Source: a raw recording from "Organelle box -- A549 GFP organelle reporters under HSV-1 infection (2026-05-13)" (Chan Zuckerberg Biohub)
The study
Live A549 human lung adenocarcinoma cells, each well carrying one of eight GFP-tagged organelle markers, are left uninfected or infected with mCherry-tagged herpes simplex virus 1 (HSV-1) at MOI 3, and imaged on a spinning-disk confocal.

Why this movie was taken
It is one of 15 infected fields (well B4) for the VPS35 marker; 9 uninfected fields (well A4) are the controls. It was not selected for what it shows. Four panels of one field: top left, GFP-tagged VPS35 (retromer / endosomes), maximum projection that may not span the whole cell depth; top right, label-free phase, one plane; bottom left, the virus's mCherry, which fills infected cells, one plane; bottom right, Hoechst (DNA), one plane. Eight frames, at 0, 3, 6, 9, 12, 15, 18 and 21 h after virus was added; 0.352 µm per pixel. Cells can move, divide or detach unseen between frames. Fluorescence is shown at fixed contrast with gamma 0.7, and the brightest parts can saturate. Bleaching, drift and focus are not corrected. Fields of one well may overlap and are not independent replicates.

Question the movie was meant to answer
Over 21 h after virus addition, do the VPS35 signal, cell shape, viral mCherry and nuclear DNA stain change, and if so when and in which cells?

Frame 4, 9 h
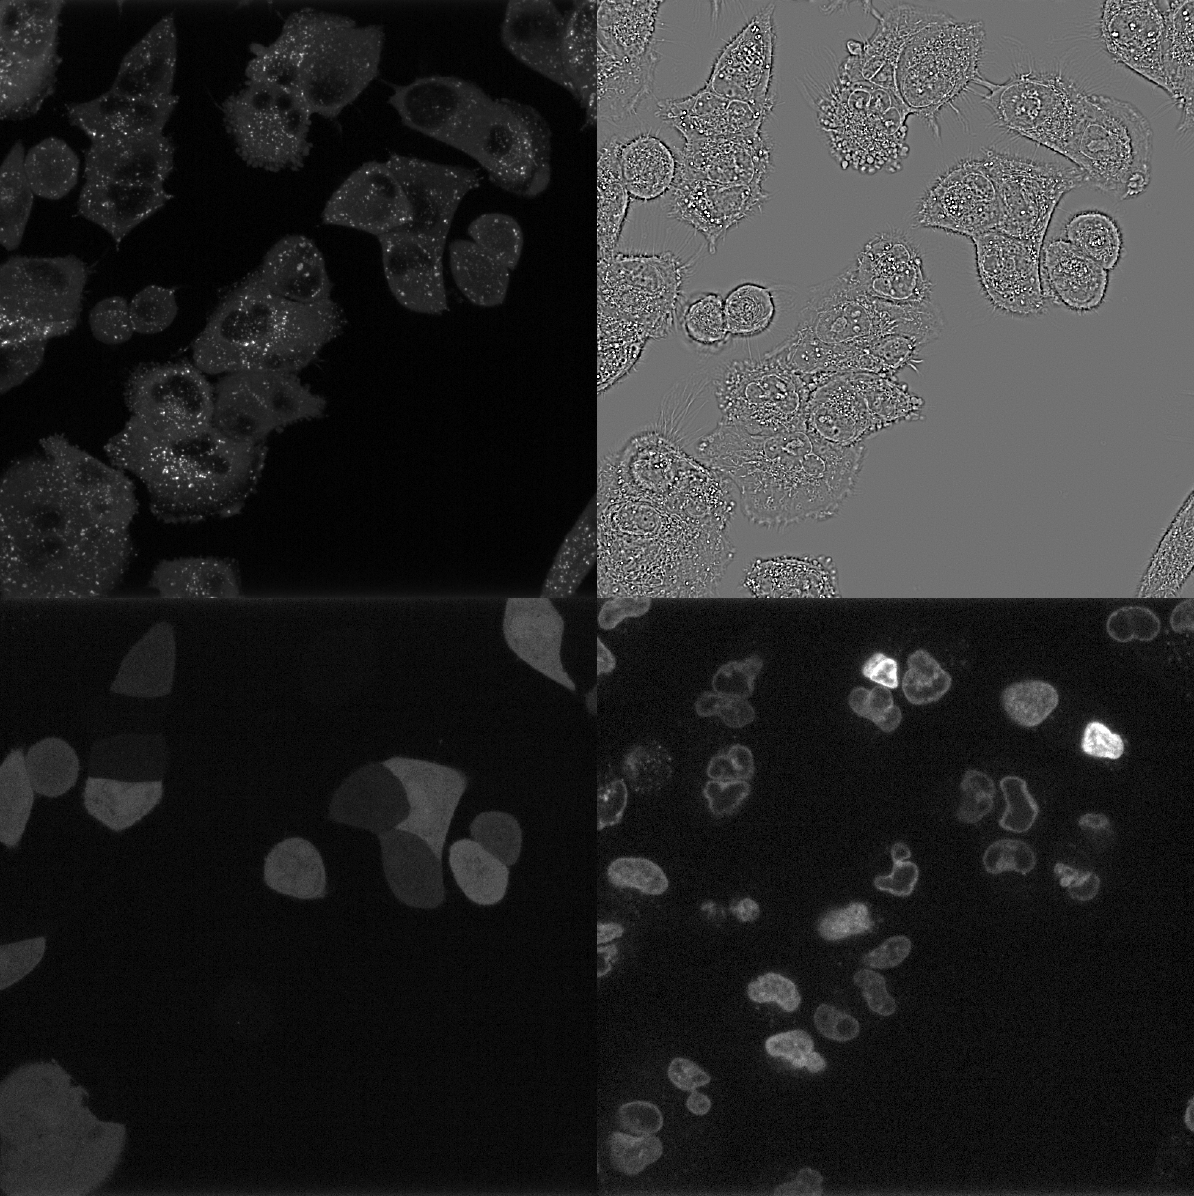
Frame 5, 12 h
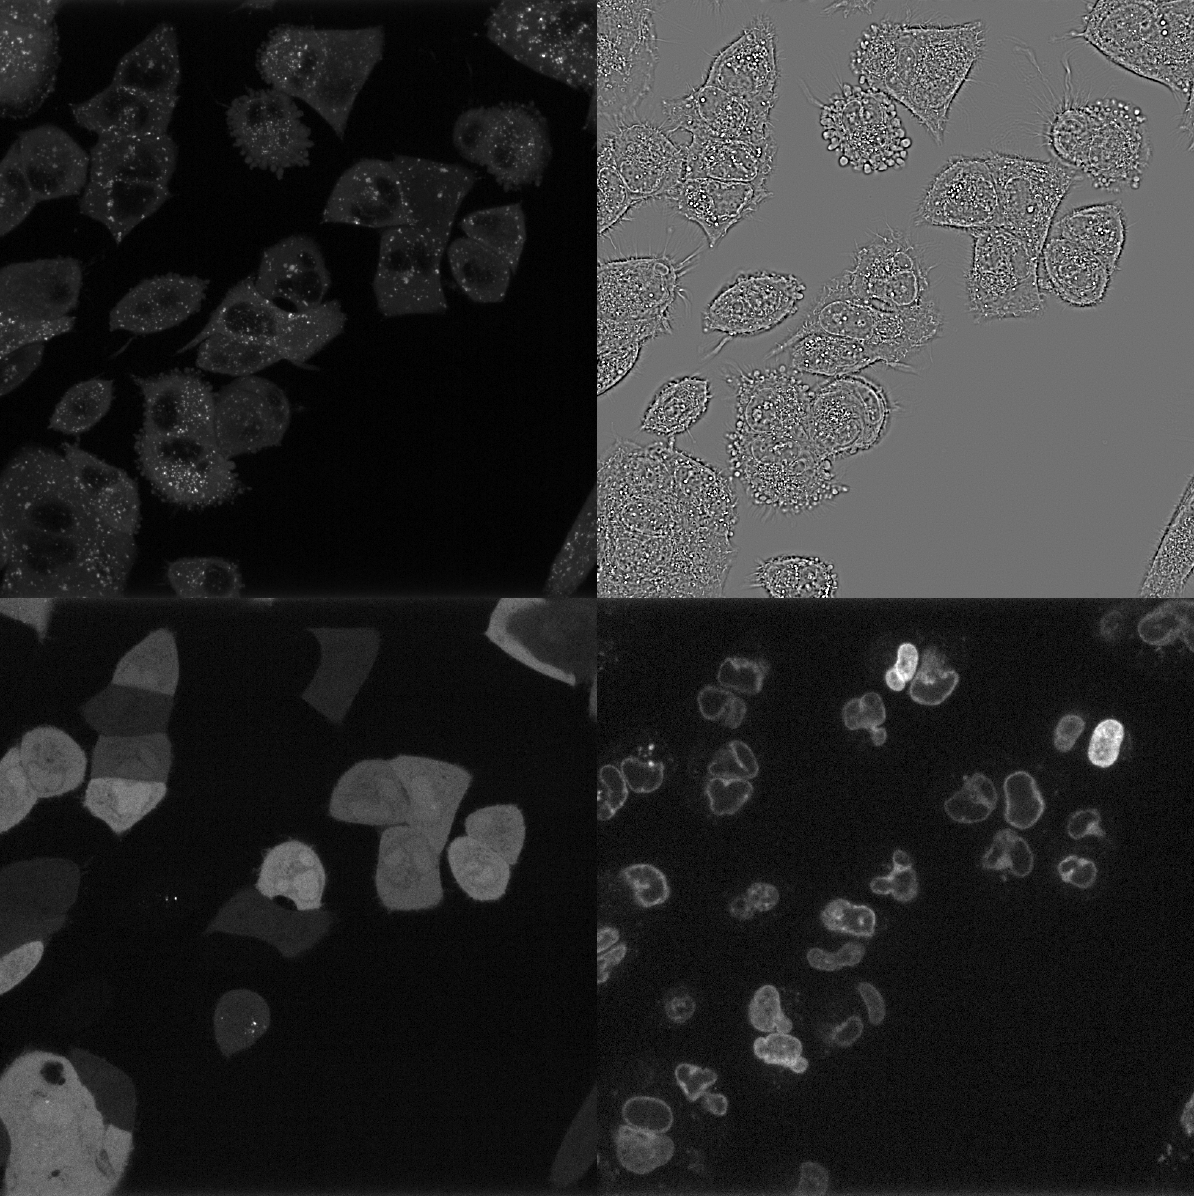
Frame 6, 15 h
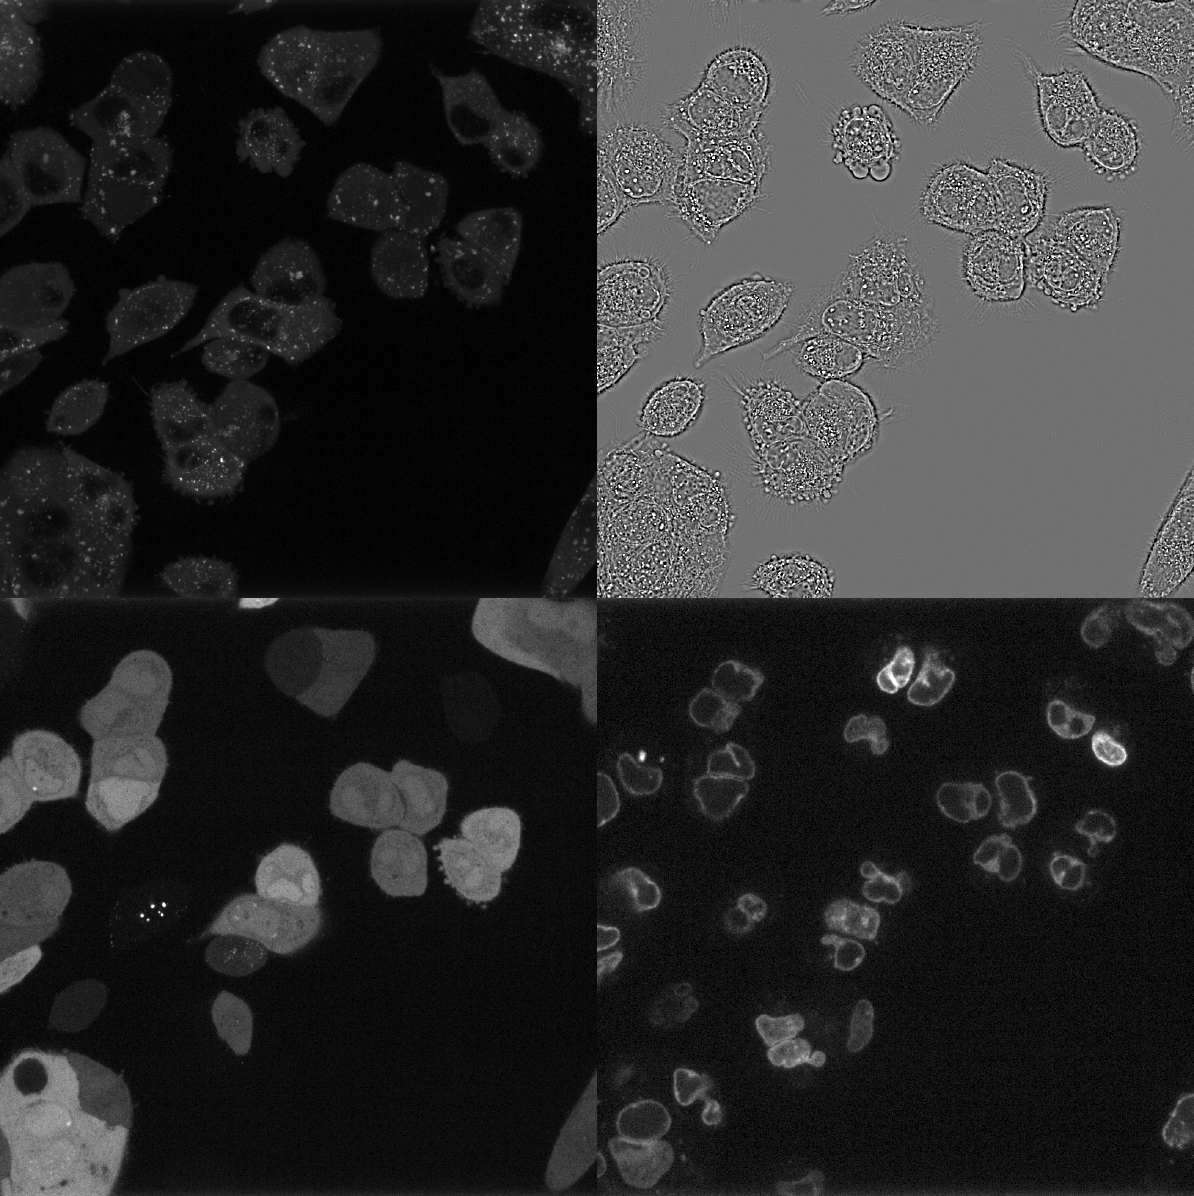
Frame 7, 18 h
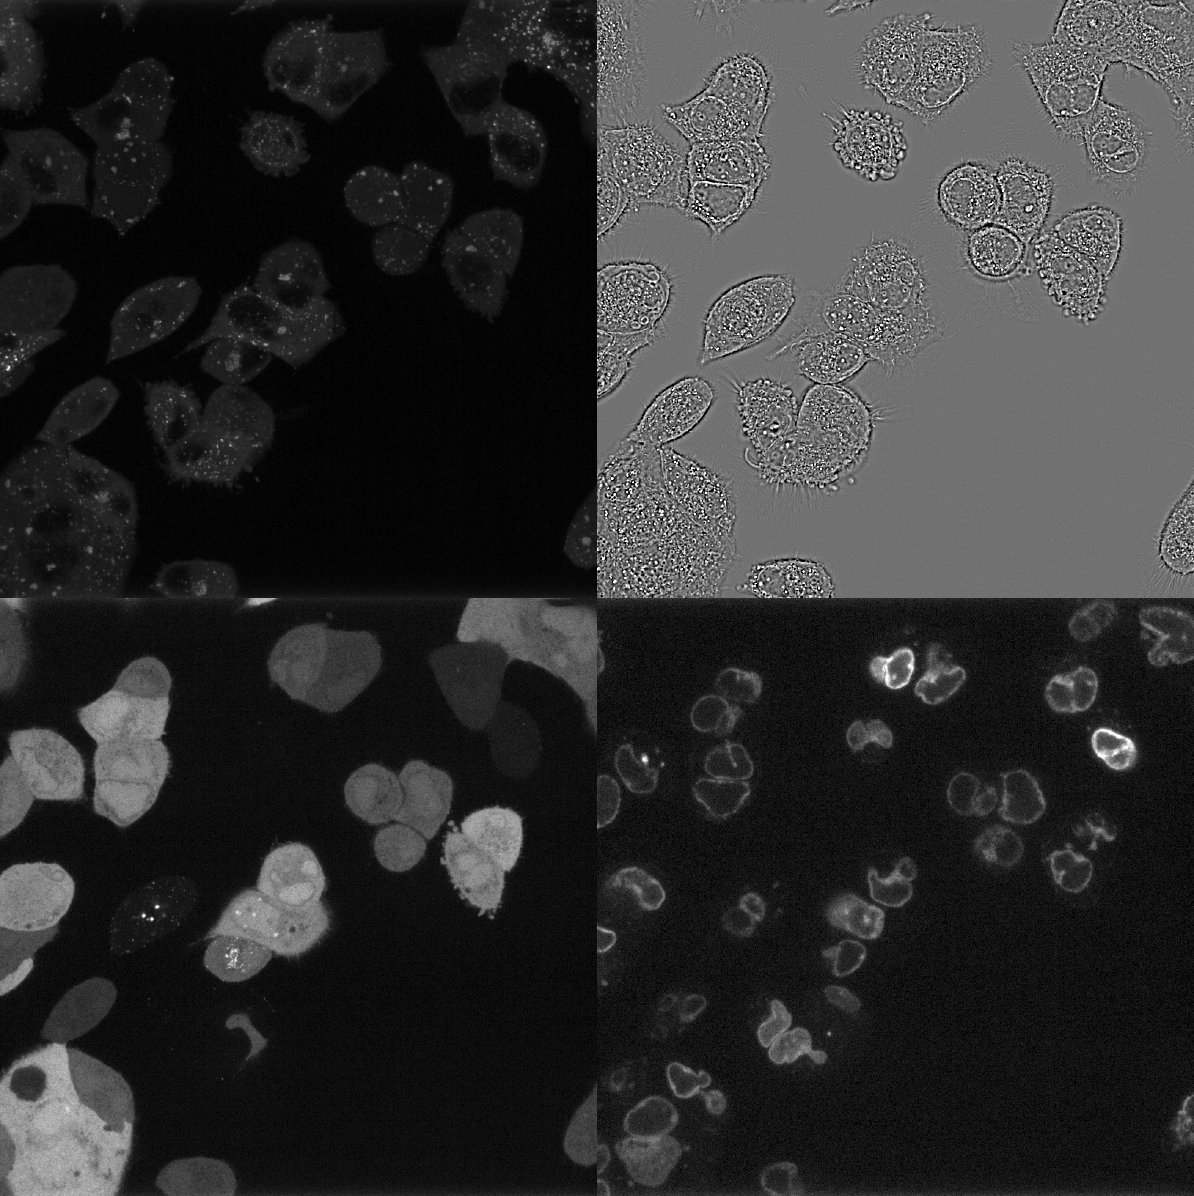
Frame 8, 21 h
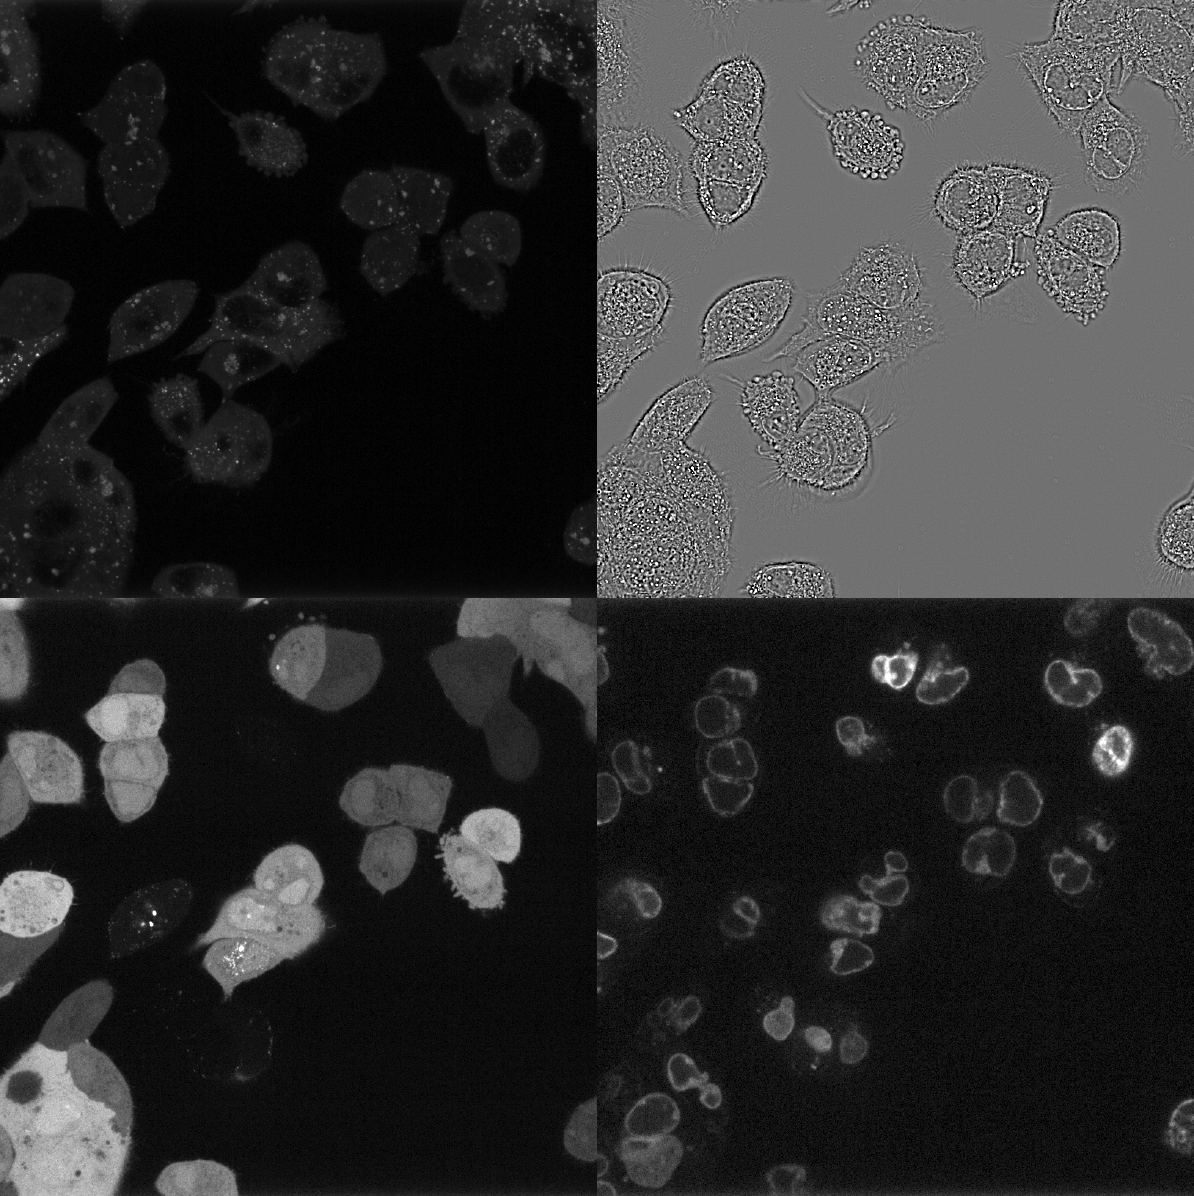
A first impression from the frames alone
Bright mCherry foci over nuclei in a cell whose cytoplasm stays nearly dark. Seen: two mCherry specks at 12 h become several over both nuclei by 15 h and persist to 21 h. The cytoplasm stays far dimmer than in other positive cells, while both nuclei hollow. Diffuse cytoplasmic and focal nuclear reporter therefore separate for at least 9 h. Known: HSV-1 builds nuclear replication compartments and capsids. Inference: this may be a slow or partly blocked infection in which viral protein collects in nuclear foci without the usual bulk expression. The record does not say what mCherry is fused to, and one confocal plane cannot fully exclude specks lying above or below the nuclei.

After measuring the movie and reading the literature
Red viral specks over nuclei of dim cells
In one herpes-infected cell the red viral label gathered in a few bright specks at its two nuclei while the rest of the cell stayed almost dark for nine hours; similar nuclear specks were found in a minority of nuclei in all four infected fields and in none of two uninfected fields, but what the specks are made of is untested.

What cannot be tested here comes first: the record names no mCherry construct, there is one mCherry plane and no capsid stain. The identity and exact depth of the specks, and any cause, are inference.

The observation itself holds for one cell over four frames. Two saturated specks lie over the nuclei at 12 h and several persist to 21 h, while cytoplasm rises only from 1.5 to 22 units against 148 to 245 for typical positive pixels. Both nuclei hollow from 15 h. By 18-21 h some specks are beside rather than inside the strict nuclear mask (1 of 6 and 3 of 5 inside). Small puncta appear elsewhere in the cell. The cell seems to have begun and then undone a division between 6 and 12 h.

Focal nuclei are not unique to this cell. With a border-guarded detector they number 0 of 243 nuclear detections at 0-3 h, 15 of 112 at 12 h and 24 of 105 at 15 h over four infected fields of one well, and 0 of 430 in two uninfected fields. An earlier detector overcounted and is withdrawn. Several focal cells show specks within or on the rim of hollow nuclei. Against this, an unselected count of all bright peaks showed no nuclear excess in the main field, although it did in other3 and other2 at 12 h.

Seven other focal cells were followed. All were dim at first and all reached at least 119 units within 6 h, five passing 200 by 21 h and two levelling off lower; the target reached 42 in 9 h. So the long-dark state was seen in one cell. It is most simply a slow infection, but a block is not excluded. Some equally dim cells have no foci, so dimness is not the whole explanation.

The likeliest reading is labelled virion protein, or its aggregates, gathering in the nucleus. Large specks are VPS35-poor; small puncta tend to coincide with VPS35, which leaves uptake into endosomes open for those.

Could data handling make it? Clipping and gamma exaggerate contrast, but the dim cytoplasm is measured after inverting gamma. mCherry is not projected, so projection did not create the specks; a thick optical section could still place specks over a nucleus. GFP is projected, so overlap of small puncta with VPS35 may be superposition. Bright cells hide weak foci, so the fraction of focal cells is uncertain.

Nearest paper opened: PMC3432071, with nuclear single, grainy and aggregate patterns of tagged VP26. PMC3116869 shows focal versus filling labels side by side. What remains new is one slow, nearly dark live example.

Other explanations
1. mCherry taken up into endosomes or lysosomes above, below or between the nuclei (about 15% for the large foci; quite possible for the small puncta). For: VPS35 raised at small puncta, edge-matched p 0.019, 0.076, 0.010 with n 4, 17, 24; foci at 18-21 h partly outside the strict nuclear mask; no nuclear enrichment of peaks in the main field. Against: large foci are VPS35-poor (34 vs 52, 19 vs 45, 21 vs 40), foci are inside hollow nuclei in other cells. VPS35 does not mark lysosomes, so this is not excluded.
2. Free mCherry condensing or misfolding in the nucleus (about 15-20%). For: diffuse label fills cytoplasm and nucleus. Against: foci when the diffuse pool is almost nil.
3. Mixed stock or cleaved fusion, one product focal and one diffuse (about 20%, overlaps the main explanation). For: focal, diffuse and combined cells coexist. Against: seven of seven focal cells followed later became more diffuse. Untestable without the genotype.
4. Truly blocked infection (about 15%). For: about tenfold dimmer than typical positives to the end of the movie, and n = 1. Against: still rising, nuclei hollow.
5. Autofluorescence, bleed-through or noise (<2%): 0/430 uninfected nuclei, VPS35-poor foci, four consecutive frames.

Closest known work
Nearest: PMC3432071 (opened). HSV-1 with fluorescent VP26 capsid protein; nuclei scored none / single / grainy / aggregate, with nuclear aggregates in 25% of nuclei at 6 h for one tagged strain, cytoplasmic capsid dots, and dependence on tag, cell type and stage. Same: bright nuclear foci and grainy nuclei in a subset, plus cytoplasmic puncta. Differs: fixed Vero cells, known tag, capsid antibodies. Left as new: only that one live A549 cell kept foci with a nearly dark cytoplasm for 9 h.
PMC3116869 (opened): pseudorabies VP26-mRFP gives punctate nuclear, then cytoplasmic label; a second virus's free reporter fills cells; dual infection shows both. Differs: deliberate two-virus neuronal tracing.
PMC5773220 (opened): HSV-1 Cherry-VP26 exists; passages read concern incoming capsids and import.
PMC6570482 (opened): cell-to-cell variation in HSV-1 timing, rate and abortive infection; cell-cycle effects. Differs: no nuclear reporter foci in the passages read.
Not opened, openings only: PMC10374626, PMC10901367, PMC5977239, PMC12716837.

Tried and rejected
First detector and its counts: withdrawn; the a check montage shows false calls at cell borders and in dim nuclei. Its positive control recovered 92 of 94 injected amplitude tests (spots of 60-400) in uninfected nuclei's low background (so zero there is informative), but few weak spots in infected nuclei: at amplitude 60, 3/11 dim and 0/4 bright in each of two fields; at 150 bright nuclei 0/4 and 1/4; at 400, 4/4 and 3/4. Bright cells therefore can hide foci. Injection was not repeated on the a check detector, whose uninfected zero rests on an absolute threshold of 80.
Unselected nuclear enrichment of all peaks: mixed, absent in the main field.
First VPS35 overlap run: mask had holes, discarded for a check.
'Main G' in a check: the coordinates joined two different cells, dropped.
Bleed-through and autofluorescence: rejected.
Separate permanent class: not supported by 7 followed cells, not excluded.

